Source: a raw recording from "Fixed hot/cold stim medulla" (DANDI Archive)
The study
The authors image live larval zebrafish by two-photon microscopy while water flowing past them is warmed and cooled, asking how medulla neurons represent hot and cold.

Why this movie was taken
It is one of many planes recorded one after another, each during its own run of the same temperature sequence, to sample neurons through the hindbrain. It was not chosen for what it shows and may be uneventful. Fish 95, 6 days old, nac -/-; Elavl3-H2B:GCaMP6s, plane index 9, aimed at the medulla; neighbouring regions may be included. Each small spot is a neuronal nucleus, brighter when its neuron is active. One grey panel, 0.893 µm pixels, 0-1068 s, 171 frames, each a 6.3 s average of 15 raw frames, so fast events are blurred. Lightly smoothed, fixed contrast, no motion or bleaching correction; focus can drift, fine speckle is photon noise, and the picture may be rotated or mirrored. Approximate water temperature (°C): 24.6 to 29 s; 18.6 at 77; 25.1 at 103; 24.0 at 136; 30.7 at 162; 28.6 at 195; 33 at 214-225; about 32 at 254-320; 18.7 at 418, held to 500; 25 at 547-629; 32 at 661-733; 25.5 at 809; 24.5 at 867; 18.6 at 923, held to 971; 28.3 at 1009; 25.1 at 1050; 29.0 at 1068.

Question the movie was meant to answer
Does the fluorescence of nuclei in this plane change with water temperature, and if so, which ones, when and in which direction?

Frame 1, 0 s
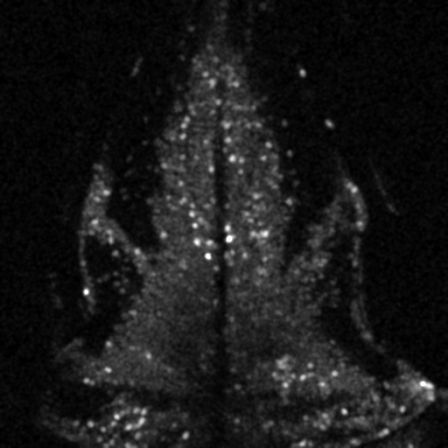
This is the hindbrain of a living 6-day-old zebrafish, its two halves mirrored across a dark midline. The tissue probably narrows caudally through the medulla toward the spinal cord and widens rostrally toward the cerebellum, with midbrain possibly beyond the dark transverse cleft. The dark lateral pockets flanked by thin labelled strips are probably ear or other non-neural spaces, with nearby sensory ganglia or hindbrain edge.

Elavl3 drives H2B-GCaMP6s in most neurons. When a neuron fires, calcium enters the cytoplasm and reaches the nucleus, where the sensor brightens; it then fades over seconds, so each nucleus reports recent, summed firing. In fish, temperature is detected by trigeminal and other somatosensory neurons, whose signals reach hindbrain circuits that adjust swimming. The experiment asks whether medulla neurons here track warming, cooling, or absolute temperature.

At about 24.6 °C, before the first cooling, most nuclei are dim, with a scattered minority bright, including a paramedian cluster on both sides of the mid-medulla and groups in the rostral tissue. These neurons may be tonically active, but strong sensor expression or high resting calcium would look the same. One frame cannot separate these; a change tied to temperature would.

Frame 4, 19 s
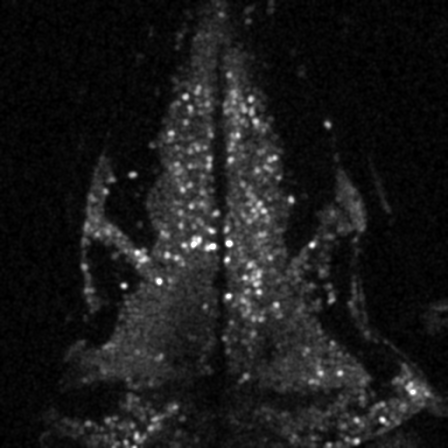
The imaging plane is still settling through the hindbrain, so much of this change reflects different neurons coming into view rather than neurons changing their firing. The caudal taper, the midline gap and the lateral ganglion-like strips all change form together, mostly in the first 6 s, and the water is still steady near 24.6 °C. The bright nuclei at 0 s are therefore not a safe baseline for the cells seen now.

From 13 to 19 s the medulla holds its outline better. The paramedian nuclei stay bright in nearly the same places, which fits tonic firing or strong sensor expression. Over the same 6 s, a group of nuclei just rostral to them brightens in one half of the hindbrain, with little matching rise in the other half. This could be a spontaneous one-sided burst, as known from turning-related hindbrain circuits in other larval zebrafish work, but residual drift of a tilted plane could also produce it. Neither needs a temperature response.

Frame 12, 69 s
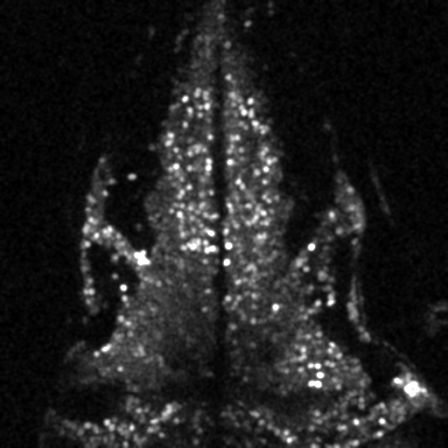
Neurons through the medulla become more active as the water cools, a first candidate cold response. The signal in both halves is flat until 57 s, when the water has already fallen to about 21 °C, then nearly doubles by 69 s, near 19.6 °C; the ganglion-like strips rise with it. The nuclear pattern changes little from one frame to the next, so most of this is the same nuclei brightening. A rostrolateral group rises strongly on one side from 50 s and only weakly on the other. The cluster where a lateral strip meets the hindbrain brightens from about 13 s, so most of its rise comes before cooling, while the plane is settling.

The earlier one-sided group fades by about 38 s, which favours a spontaneous burst over lasting drift. The paramedian nuclei stay bright throughout, so they show no clear cold dependence.

Cold-sensitive somatosensory input probably recruits these neurons, but arousal or swimming could too. Cold may also brighten the sensor or slow its decay, though the uneven pattern argues against that alone. A few isolated nuclei disappear, so slow focal drift contributes a little. One ramp cannot separate cooling from absolute cold; the rewarming will help.

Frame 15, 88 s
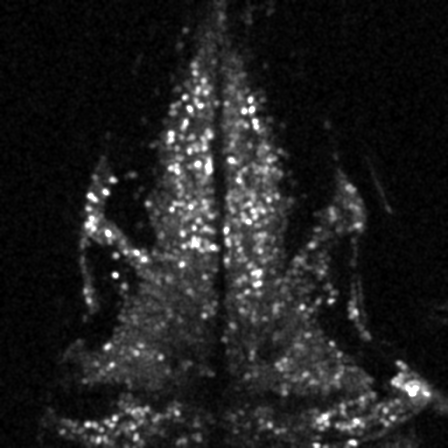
The medulla reaches its highest activity so far at the coldest point and holds near it as the water rewarms, from 18.6 °C near 77 s to about 21 °C. Nuclei in both halves, the caudal tissue and one ganglion-like strip are brightest at 75–88 s, with only a slight decline in the half that holds the rostrolateral group. Signal that stays this high once warming has begun does not follow falling temperature alone; absolute cold, slow clearing of nuclear calcium or a lasting aroused state would all fit. The rostrolateral group dims gradually from 75 s and has lost most of its signal by 88 s, as neurons driven by falling temperature might, but equally a brief burst.

Different cells are also drifting into the plane. Isolated nuclei beside the hindbrain fade while others appear nearby, the cluster at the lateral strip's junction shrinks to two nuclei, and new nuclei brighten farther along the strip. The paramedian cluster persists on one side, but its partners across the midline dim, as a tilted, drifting plane could produce. Drift is unlikely to explain the main rise, however: at a roughly similar depth at 13 s, near 24.6 °C, the medulla carried less than half this signal. Only repeated responses in trackable nuclei would establish cold sensitivity.

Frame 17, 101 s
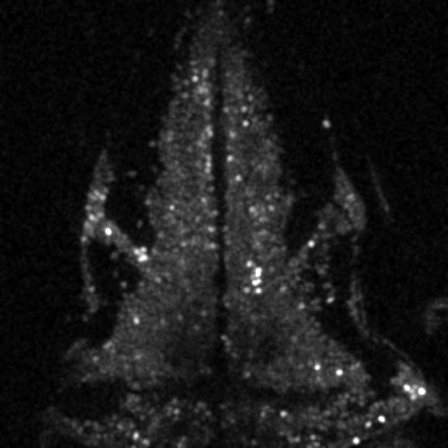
Most visible medulla neurons become dim in both halves in a single step between 94 and 101 s, losing about 70% of their signal as the water warms from about 23 to near 25 °C. Until 94 s they had stayed close to their maximum. Loss of cold drive could explain this, since nuclear sensors can clear with a half-time of about 2 s in cultured cells (PMC4244806, GCaMP3), but only if nearly all of them stopped together. The dimming lags the coldest point by about 20 s, so it fits a return toward neutral temperature better than immediate shutdown when warming starts.

The imaged cells have changed too, however. Isolated nuclei beside the hindbrain nearly vanish, a compact cluster reappears at the lateral strip's junction, and a separate nucleus becomes bright near the opposite strip. The tissue probably moved back toward its earlier depth, perhaps because temperature shifts it reversibly; such motion could mimic the end of a cold response.

The dimming is not universal: a small one-sided group in the rostral medulla stays bright and shows more nuclei by 94 s, and two nuclei farther rostral on that side brighten. These may be warming-related or spontaneously active, or newly in focus.

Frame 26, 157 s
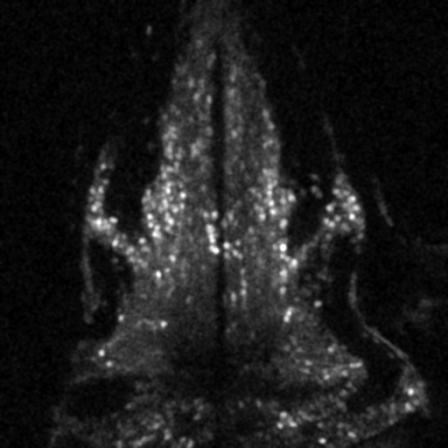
Warming now coincides with an abrupt, two-sided brightening of lateral medulla neurons and the lateral ganglion-like strips, the first candidate heat response. It appears between 151 and 157 s, as the water rises from about 28 to 29.5 °C, while the medulla was still mostly dim at 151 s. Heat-sensitive somatosensory neurons probably recruit hindbrain cells here, but a swim or struggle evoked by heat could do the same.

Movement also contributes. At 157 s many nuclei look stretched along the body axis, the tissue edges change and new nuclei enter one lateral pocket, so different cells are partly being sampled. Persistence in a settled plane would support real activity.

Earlier, near 24–25 °C, the medulla was quieter. The one-sided rostral group had faded by 113 s, which weakens a lasting warm response. Scattered neurons brightened briefly at 126 s, and nuclei flanking the midline changed their left-right balance, favouring one side at 126–138 s and the other at 151 s, probably spontaneous activity, though small shifts in depth could contribute.

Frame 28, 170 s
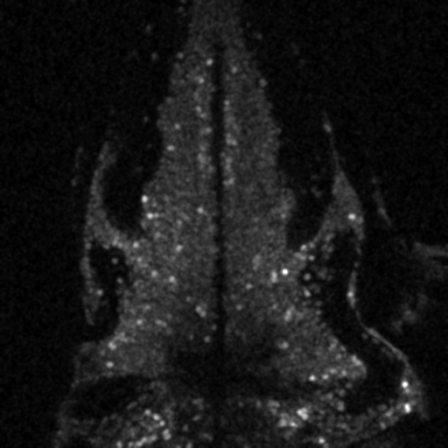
The lateral medulla's candidate heat response is brief: it fades while the water is still near its 30.7 °C peak. By 163 s the ganglion-like strips and both lateral groups have dimmed and the nuclei look round again. At 170 s, at roughly 30 °C, only a few lateral nuclei stand out. This fits neurons driven by rising temperature, or by a brief heat-evoked movement, with nuclear calcium clearing over seconds. It argues against steady firing to absolute warmth.

The later loss is less trustworthy. The paramedian cluster, still strong on one side at 163 s, is gone at 170 s, together with isolated bright rostral nuclei. Over the same step, nuclei in the lateral pockets change, and rows flanking the caudal midline and the rostral hindbrain margin become distinct. Tissue displacement probably brought other neurons into the plane, so the activity at 157 s did not persist in a settled plane and remains only a candidate. A pair in the far rostrolateral tissue stays bright, suggesting no general sensor loss in heat.

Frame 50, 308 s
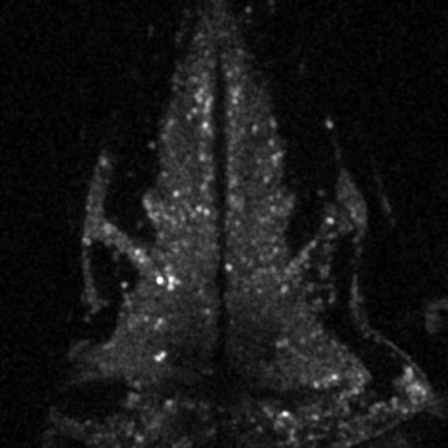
A heat response now recurs, and this time it outlasts the temperature rise. Both halves of the medulla are mostly dim at 195–201 s, but at 207 s, at about 31.5 °C, lateral groups beside the ear-like pockets brighten on both sides, with a broader caudal burst mainly on one side. The burst has faded by 239 s, fitting a swim or a response to rapid warming, whereas the lateral groups stay active through 283 s near 32 °C. I therefore dismissed sustained warmth coding too readily at 170 s; those cells may need hotter water or have been out of plane.

By 308 s the lateral groups have weakened although the water has not cooled. Adaptation of heat input or of the circuit is possible, but the tissue drifts steadily in depth from about 251 to 308 s, so the same cells may simply be leaving the plane. A compact cluster inside the medulla, just medial to the junction of one lateral strip, strengthens from 239 s and stays bright through 308 s, while counterparts opposite have faded. It lies about 25 µm from the strip-junction cluster seen earlier in the cold, so it is a separate group and a new candidate for sustained heat. The true junction cluster is dim at this time.

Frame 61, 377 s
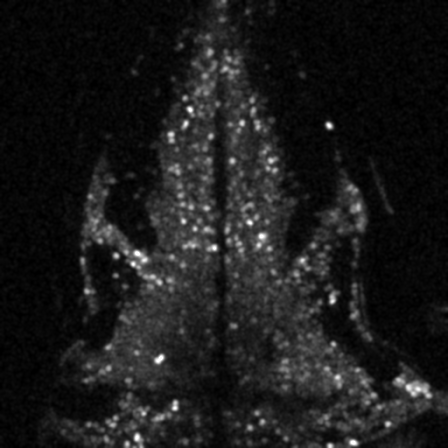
Cooling now coincides with a broad rise in medulla activity, repeating the candidate cold response of 69 s. Both halves are quiet and steady from 339 to 358 s while the water falls from about 29 to 27 °C. Nuclei then brighten in both halves at 364 s, near 26 °C, and roughly double their 339 s signal by 377 s, near 24 °C (interpolated). Both ganglion-like strips brighten too. Because the rise starts well above 18.6 °C, falling temperature could explain it better than absolute cold; release from heat-driven inhibition could too.

The cluster inside the medulla that stayed bright in heat loses most of its signal between 352 and 377 s, as heat-driven neurons would. The separate junction cluster, at the end of the lateral strip, instead strengthens.

The plane shifts through the same period: pocket nuclei are exchanged and the medulla's lateral edge and rostral margin change form. A bright rostral pair persists, so some cells remain trackable, but the shift could supply part of the apparent recruitment and part of the loss of the heat cluster. The quiet medulla seen at 101 s near 25 °C was at another depth and is not a clean comparison.

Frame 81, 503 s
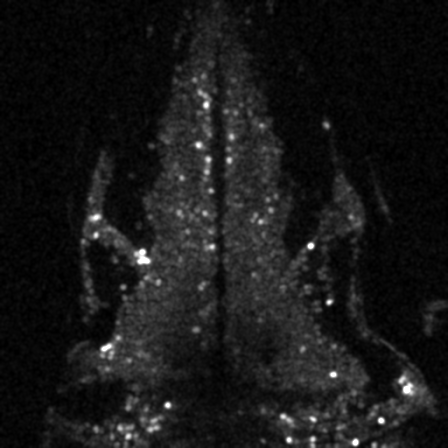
The medulla's cold response peaks before the water is coldest and then partly adapts. Nuclei in both halves are brightest near 402 s, at about 21 °C, while lateral groups of the rostral hindbrain peak slightly later, at 408–415 s. By 434 s the medulla has lost roughly a quarter to a third of its signal, although the water has only just reached 18.7 °C and the tissue has hardly moved. Rewarming cannot explain that early decline, which favours neurons driven by falling temperature, with adaptation probably in sensory input or the hindbrain circuit.

The two halves then part. One has lost about 70% of its peak by 446 s, with the strip on that side. The other falls by about half and holds that level from 446 to 496 s, dimming only as rewarming begins. The response is therefore a mixture: many neurons adapt, while others, including nuclei flanking the midline, may signal sustained cold or simply be tonically active. A compact cluster where one lateral strip meets the hindbrain strengthens from 440 to 484 s and remains bright, another candidate for sustained cold.

The plane drifts slowly after 434 s, changing pocket nuclei and the rostral margin, so cell loss may contribute to the later quieting and to the difference between halves.

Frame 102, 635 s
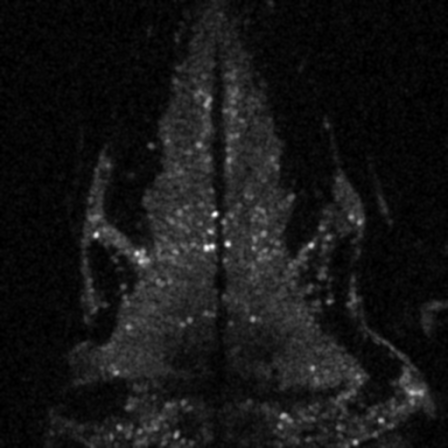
Rewarming does not broadly excite the medulla in view. By 528 s, with the water near 22 °C (interpolated), both halves are quieter. The four-nucleus junction cluster has also dimmed while still recognisable, as neurons losing sustained cold drive would.

Its disappearance by 547 s is not evidence of silencing. Strip and pocket nuclei change with it, different groups appear beside the midline, and much of this reverses by 616 s although the water stays near 25 °C. The tissue probably moved in depth with warming and slowly relaxed back, so cold-driven cells may have been out of view for much of the hold. The cluster returns dimmer than at 503 s, so its cells are visible without cold but may be more active in it.

With the water steady near 25 °C, the medulla also flares briefly at 603 s and again at 622 s, the second more strongly in one half, then quiets by 635 s. No temperature change accompanies these, so they are spontaneous, and the one-sided event resembles the burst at 19 s. Rostral hindbrain neurons in other larvae alternate between sides without a stimulus (PMC5608914). Between 616 and 635 s, a pair beside the midline and a partner opposite brighten while nearby landmarks hold; this could be an early heat response or more spontaneous activity.

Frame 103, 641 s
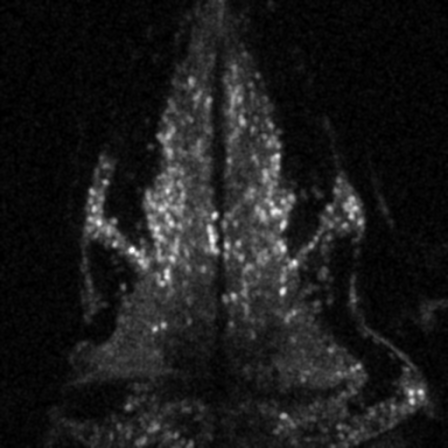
Warming from neutral again recruits the lateral medulla and the ganglion-like strips on both sides, repeating the 157 s pattern and making this the strongest heat candidate so far. In one 6 s step, with the water probably near 27-28 °C (interpolated), many nuclei brighten within tissue that was visible but dim at 635 s, extending caudally along the lateral edges. Medial and rostral hindbrain rise much less, arguing against a general sensor effect.

Onset well below 33 °C fits neurons driven by warming above neutral. Rewarming from 18.7 °C gave no comparable burst, so starting temperature also matters. Sensory neurons in the strips could drive the medulla, but a heat-evoked struggle could activate both.

Movement is evident: paramedian nuclei that were separate now merge into a streak, and one pocket's nuclei and the rostral margin change. Some recruitment may therefore be other cells entering the plane, and the next settled frames should show whether firing outlasts the movement.

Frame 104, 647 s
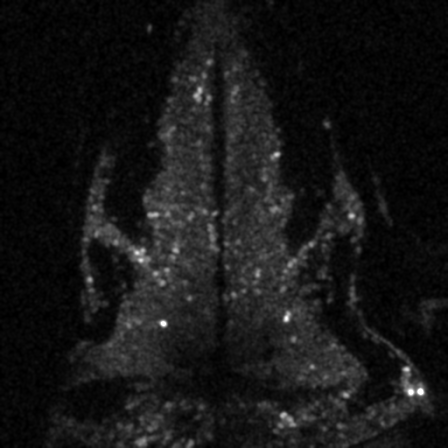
The lateral medulla's second heat candidate collapses in one 6 s step, while the water is still warming toward about 29 °C (interpolated). Both lateral groups and most of the strip nuclei dim together, so neither absolute warmth nor warming rate alone explains the burst, and my 641 s reading of warming-driven neurons is weakened. A brief heat-triggered swim or struggle, with its motor and sensory feedback activity, now fits better, although rapid adaptation remains possible.

The drop is fast for a nuclear sensor that normally clears over seconds, so displacement probably contributes. The hindbrain outline largely holds, but a compact junction cluster resembling the one before the burst returns, pocket nuclei change, and one of a rostral pair disappears while a nucleus opposite brightens. Nuclei along one level are smeared sideways, suggesting residual motion.

The bright far-rostrolateral pair persists, arguing against general sensor loss. Whether lateral neurons fire again near 32 °C would test the sustained response seen at 214–283 s.

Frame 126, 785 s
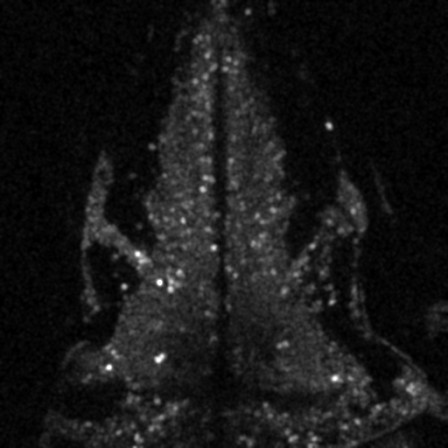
A small lateral group fires through the hot hold, partly passing the test set at 647 s. Nuclei at the medulla's edge beside one ear-like pocket are bright at 672 s and stay bright through 723 s, near 32 °C. Weaker counterparts opposite become clearer by 716 s, without the broad burst of 641 s. This fits a few neurons carrying sustained heat while most stay quiet. The group fades from 729 to 741 s, when cooling has barely begun, so loss of heat drive is uncertain: nearby nuclei also change, suggesting a depth shift.

The compact cluster inside the medulla, medial to the strip junction, repeats its behaviour of the first hot hold. It is bright at 716 s, peaks near 748–760 s at about 30 °C, then weakens as the water cools. At comparable depth near 25 °C, at 628–635 s, it was almost dark, so it is the clearest heat-related group so far and cooling did not start it.

Cooling has not yet raised the medulla as a whole. Signal in both halves stays nearly flat from 741 to 785 s, when the water is about 27.5 °C (interpolated), much as it was at the same temperature and depth during the earlier cooling at 352 s. Nuclei that appear in the caudal tip, pockets and rostral margin are probably newly imaged cells.

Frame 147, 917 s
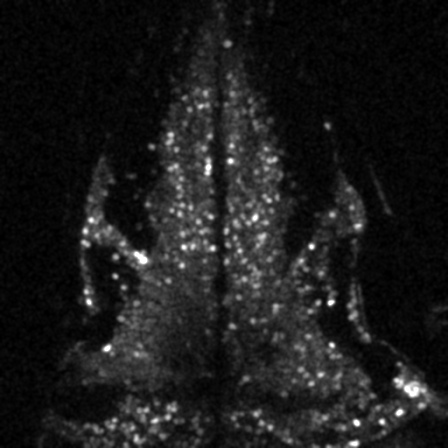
The medulla answers two successive coolings with two bouts of activity, good but not clean evidence for neurons driven by falling temperature. Nuclei in both halves brighten from 798 s and stay active to 829 s as the water settles toward 25 °C. They dim by 842–880 s, while the temperature changes little at first, then rise slightly from 892 s. The clearest step comes between 905 and 911 s, near 20 °C, when the signal rises about one and a half times while the plane hardly moves. Release from heat-driven inhibition cannot easily explain this second rise, which starts near neutral. Its greater size at only a slightly faster cooling rate suggests that absolute cold also matters, though swimming or arousal could contribute.

The ganglion-like strips brighten with the medulla, as in the earlier coolings, consistent with sensory drive. A rostrolateral group, strong on one side at 798–811 s, fades by 817–829 s and that region brightens again at 917 s. The junction cluster strengthens from 867 s, as the main cooling begins.

The tissue shifts in depth between the bouts and slowly returns, so part of the dim interval may be lost cells. At the depth and temperature of 861 s, the medulla had been about twice as active at 19 s, so background activity also varies without a temperature change.

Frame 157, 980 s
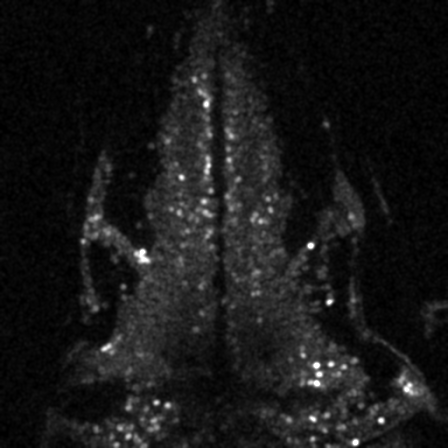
The medulla's cold response declines a second time while the water is held cold, but only in part. Nuclei in both halves are most active at 924–936 s, just after the water reaches 18.6 °C. By 961 s the signal has fallen by about a quarter in one half and a third in the other, and it then holds to 974 s, when rewarming has only just begun. One ganglion-like strip loses more than half of its signal over the same period. Adaptation in sensory input or in the circuit would explain the early fall, though reduced swimming or a slow depth shift could add to it. The activity that remains suggests that a substantial share of these neurons follows absolute cold, or is tonically active.

The junction cluster, bright since the cooling, resolves into several nuclei by 961 s, much as in the first long hold, and nuclei flanking the midline stay bright. These remain sustained-cold candidates.

The one-sided rostrolateral group peaks near 930–936 s, fades by 955 s, then recovers from 961 s as a compact subset that is bright at 980 s, near 19 °C. Its return begins before rewarming, so a spontaneous or state-dependent bout is more likely than a response to warming. The midline and medulla outline largely hold, but strips and lateral tissue drift slowly.

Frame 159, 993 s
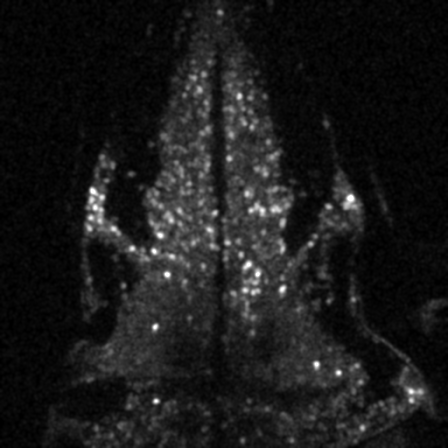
Many medulla neurons brighten during rapid warming, even from cold: nuclei rise on both sides by 993 s, at about 23 °C (interpolated), extending from the lateral edges beside the ear-like pockets into the caudal tissue. A few strip nuclei and a one-sided rostral medulla group rise first at 986 s, and the strips then light up with the medulla, which fits sensory drive but also a struggle.

Rewarming at 500–547 s recruited nothing similar, but that ramp was less than half as fast and the plane moved away during it. The 77–103 s ramp was nearly as fast, and there the medulla was also strongly active at 94 s, at almost the same temperature, with the same one-sided rostral group growing. Activity had then been high since the cooling, so whether warming drove it could not be seen. Fast warming through about 23 °C may therefore recruit these neurons each time.

The junction cluster dims at 986 s and is unrecognisable by 993 s, consistent with lost cold drive, while the rostrolateral group and tissue beyond the cleft also dim. The exchange of midline and junction nuclei suggests a depth shift, though the outline holds and nuclei stay round.

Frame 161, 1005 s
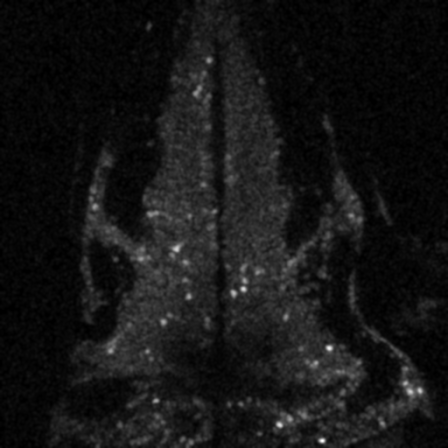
The medulla's warming burst ends while the water is still heating, from about 25 °C at 999 s to 27 °C at 1005 s (interpolated). It ends in two phases. By 999 s many nuclei have dimmed somewhat but remain recognisable, and the strips and lateral edges are still bright, which fits firing that is already waning as nuclear calcium clears. Then both halves and most strip nuclei go dark within 6 s.

That second drop, like the ones at 101 and 647 s, is too fast and widespread to be calcium clearance alone. The outline holds, but some nuclei are smeared sideways, and different ones appear in the rostral hindbrain on both sides and beyond the cleft. The fish probably moved, bringing another depth into the plane, so true silencing cannot be separated from lost cells. A few nuclei of the one-sided rostral medulla group stay bright, arguing against general sensor loss.

The continuing ramp did not visibly sustain the burst, so adaptation or a brief struggle is as likely as direct drive by warming.

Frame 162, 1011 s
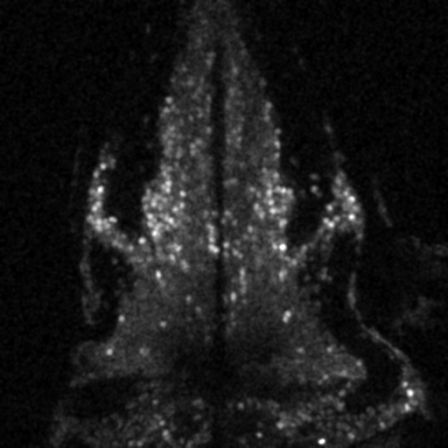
Lateral medulla neurons and the ganglion-like strips light up together on both sides as warming peaks near 28 °C, matching the 157 and 641 s bursts. This third recurrence, again at about 27–29.5 °C during warming from below, strengthens a heat trigger. The strips keep their form yet go from dim to many bright nuclei, which fits real sensory firing driving the medulla beside the ear-like pockets. A heat-evoked struggle, with its motor and sensory feedback activity, could produce the same pattern.

The tissue also moved. The sideways-smeared nuclei and several rostral hindbrain nuclei seen at 1005 s are gone, a row beside the midline and new pocket nuclei appear, and some nuclei look stretched along the body axis. My 1005 s statement that the burst ended is therefore doubtful: some active cells may simply have left the plane and returned, although a second burst is equally possible.

A nucleus beyond the cleft and the far rostrolateral nuclei stay bright throughout, and the rostral hindbrain does not brighten broadly, which argues against a general change in sensor brightness.

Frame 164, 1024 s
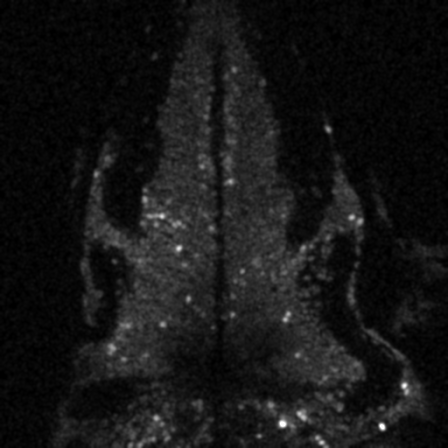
The lateral medulla and ganglion-like strips quiet within about 12 s once warming stops, with the water steady near 28.5 °C until about 1021 s. Many nuclei are dimmer but still recognisable at 1018 s, and most have faded on both sides by 1024 s, when cooling has barely begun. This fits firing that stopped soon after 1011 s, with nuclear calcium then clearing. Loss of warming drive explains it, but so does the end of a brief struggle. The water is still as warm as when the burst appeared, which argues against steady coding of warmth in most of these cells.

A row of nuclei beside one ear-like pocket stays bright, without a matching group opposite, so some neurons outlast the burst. They may resemble the sustained group at 672–716 s, though their identity is unproven.

By 1024 s different midline nuclei and rostral-margin detail appear, so a depth shift probably contributes. The paired rostral nuclei persist, brightest at 1018 s, arguing against general sensor loss.

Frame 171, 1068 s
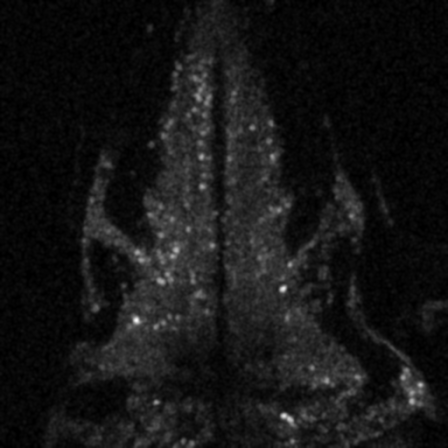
Warming is followed by a weak, patchy rise in the medulla: between 1062 and 1068 s, as the water rises from about 27.7 (interpolated) to 29 °C, scattered nuclei brighten in both halves, more in one, with the clearest gain in the heat-related cluster inside the medulla near one strip junction. The rise is far smaller than the 641 or 1011 s bursts, and the ganglion-like strips hardly change, which weakens strip-wide sensory drive as its cause. Several midline nuclei and the bright rostral pair persist across this step, so some real firing is plausible, but nuclei also shift and the recording ends before persistence can be tested.

The preceding cooling to 25.1 °C gave no broad response, although it was as fast as the first ramp at 29–77 s and faster than that of 733–809 s. Its drop was small and it never went below neutral. The plane was also still displaced by the recent warming, far from the depth at which cold-active nuclei had been seen, so those cells may simply have been out of view. The missing response is therefore weak evidence about what drives them.

The lateral row stays bright to 1049 s, then fades by 1062 s, compatible with waning heat drive. A mainly one-sided caudal row beside the midline grows from 1043 to 1062 s and is dimmer at 1068 s. Changed pocket nuclei and rostral margin by 1055 s mean a depth shift contributes to both.

